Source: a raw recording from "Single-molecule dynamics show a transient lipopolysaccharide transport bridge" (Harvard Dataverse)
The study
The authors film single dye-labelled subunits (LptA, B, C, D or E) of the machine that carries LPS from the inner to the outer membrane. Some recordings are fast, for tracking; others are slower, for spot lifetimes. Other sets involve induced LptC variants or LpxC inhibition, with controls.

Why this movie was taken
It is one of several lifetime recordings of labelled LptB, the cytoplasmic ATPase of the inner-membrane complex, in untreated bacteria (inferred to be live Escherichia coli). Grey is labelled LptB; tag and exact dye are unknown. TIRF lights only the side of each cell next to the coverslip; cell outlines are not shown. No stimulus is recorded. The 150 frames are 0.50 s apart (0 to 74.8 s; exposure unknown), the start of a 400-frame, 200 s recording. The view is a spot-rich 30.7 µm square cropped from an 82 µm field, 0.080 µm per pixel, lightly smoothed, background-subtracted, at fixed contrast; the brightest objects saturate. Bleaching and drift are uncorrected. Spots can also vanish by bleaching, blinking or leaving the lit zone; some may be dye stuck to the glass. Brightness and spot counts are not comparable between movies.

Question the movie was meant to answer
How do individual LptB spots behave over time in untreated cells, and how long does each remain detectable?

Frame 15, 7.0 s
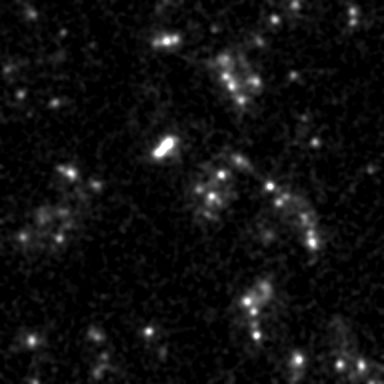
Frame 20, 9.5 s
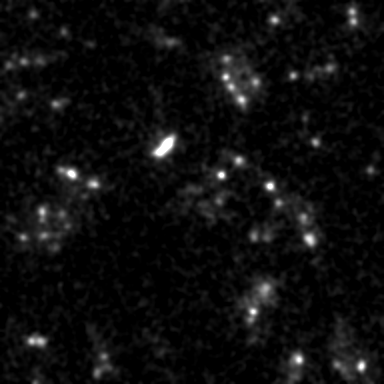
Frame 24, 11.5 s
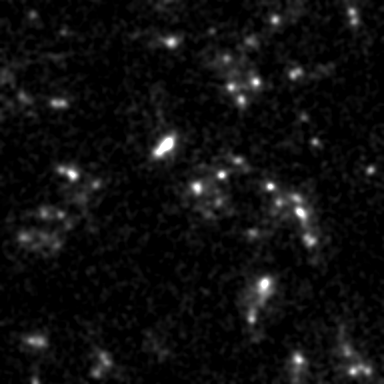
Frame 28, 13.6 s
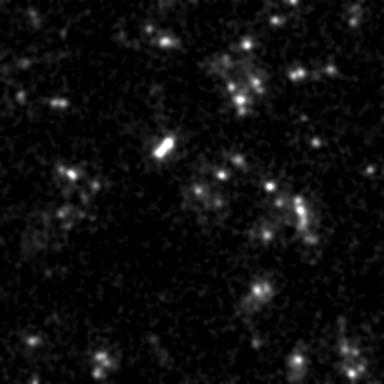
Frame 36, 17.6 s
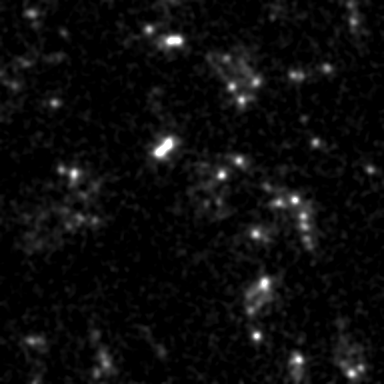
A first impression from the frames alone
A dim LptB spot with an apparent hold of about 50 s, whose start and end are both seen, arises from and returns to a mobile strand. Seen: from 1.5 to 7.0 s this place shows a shifting elongated streak, with the sharpest point displaced at 6.0 s. From 8.5 s a dim, sharp spot sits within about a spot width of one position in every sampled panel to 59.7 s. By 60.7 s it is replaced by a faint streak along the same line. The notes do not follow it, and the summary names a 41 s spot with an unseen start as the longest hold. Inference: the hold begins and ends in moving LptB inside an apparent cell, so dye on glass is a poor explanation. If real, it is the best complete long confinement in the movie. It also suggests bleaching need not limit all dwells to a few seconds. Replacement between sampled panels remains possible.

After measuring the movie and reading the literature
One LptB spot held still for 52 seconds
One labelled LptB spot in what looks like a thin bacterium stayed at one place for about 52 seconds, but its end was a loss of light with no visible return to motion, and shorter clean stays of 20 seconds or more occur in most of the other movies checked.

LptB powers LPS export from the inner membrane. A labelled LptB that stops moving may have joined a transport complex, so how long it stays still matters, provided that the end is not simply the dye dying. Three tests needed to settle that are missing: cell outlines, a glass-only control and a bleaching control.

The long hold itself is seen. One spot sits at one place in 106 of 106 frames, from about 7.0 to 59.5 s. Its scatter is about 36 nm per axis, close to that of a fixed neighbour, its amplitude never reaches background, and it falls dark within about one frame. Drift is at most 0.3 px. One molecule or complex is the simplest reading, but a borderline change near frame 46 and a dip at frames 84-85 leave room for a replacement.

The start differs from the description. Another spot occupied a place 0.6 µm away in frames 9-14. In frame 14 both places were lit, with a summed brightness of 289 against at most 251 in 68 later frames. The long hold probably began with a second molecule arriving, though this rests on a single frame.

The end was misread. The streak said to replace the spot is also there during the hold. When the spot stopped, haze along the strand fell by about 2.6 units, where a return of all or half of its light would have raised it by 9 or 4.5. The strand lost about one spot's worth of light. That favours bleaching or loss from the lit layer. The control for this test failed, because an earlier dispersal in the same strand also lost light, and a molecule on the far side of the cell would be dark. So 52 s is best treated as a lower limit.

How unusual is it? Loose linking suggested long holds were plentiful, but most of those tracks lie in crowded places and fail a stricter rule. Under that rule seven clean complete LptB holds of 20 s or more remain, in three of four LptB movies, and one of the seven, this one, exceeds 100 frames. LptC has one clean hold in each of two movies. Shorter long holds therefore repeat, but this duration does not in the five other movies opened. Seven events are too few to call it exceptional; the pooled loss rates would let roughly 28-45% of such holds last this long.

The excerpt covers 75 s of 200 s, so holds that outlast it are cut, which biases complete holds towards short ones. Smoothing, contrast and cropping cannot create the stop.

Whether the still LptB belonged to an LPS bridge is untested. The source paper could not be read; its record lists these files as lifetime data. The nearest paper opened, on PBP1A, reports mobile and immobile single molecules in E. coli. What is left is one clear duration for one spot.

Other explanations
1. The molecule resumed motion, as the reader says: about 20%. For: a streak at frames 121-122. Against: haze falls rather than rises, and the streak was there before. Motion out of the lit layer stays possible.
2. Successive molecules at one site: about 15%. For: the dip at 84-85 and the borderline change point. Against: no dark frame, no shift, no clear step. A swap within one exposure at the same place cannot be excluded.
3. Dye on glass: about 8%. For: immobile, scatter like other fixed spots; no glass control. Against: starts from a streak on the axis of an apparent cell.
4. At the onset, one molecule hopping from 244.5, 164 rather than two emitters: about 25%. For: sequential sites of similar brightness. Against: summed light at frame 14 exceeds all 68 null frames. A passing third molecule could add light.
5. Artefact: unlikely. Drift at most 0.3 px; consecutive frames all differ; fixed contrast and smoothing cannot make a one-frame stop at one spot.

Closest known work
Nearest opened: PMC5078992 (only the abstract passage was returned): single PBP1A molecules in live E. coli are split into mobile and immobile populations. Same kind of behaviour, different protein; no dwell times seen there. 
PMC11898776 (opened): cites the source for single-molecule detection of Lpt bridges in E. coli; no LptB dwell times in the passages read. 
PMC12738788 (opened): LptB2FGC structures; nothing relevant in the matches. PMC13742822 (opened): no match. 
PMC10842706 (source): tried, not readable. PMC5147803 (not opened, abstract): confined mobility of TonB and FepA. 
Left as new: one well-resolved duration for one LptB spot, which the source may already include.

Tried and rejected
Longer complete holds in another LptB movie (frames 3-137, 15-128, 17-138): these fail the strict rule, so I do not claim them as cleaner or longer examples. 
Loose tail hazard 0.0192 per frame (50 losses in 2,606 frames) becomes 0.0120 (12 in 998) with the strict rule; by inference 28-45% of holds reaching 40 frames would reach 106, from few events. The observed clean share is 1 of 7 for LptB. 
Light balance as proof of bleaching: positive control failed. 
Dark gaps in LptC: loss per frame beyond 40 frames 0.028 at 0.5 s and 0.030 at 1.26 s (10 and 6 losses), but 0.026 and 0.046 at 20-40 frames (13 and 13). Not decisive; laser settings unknown.

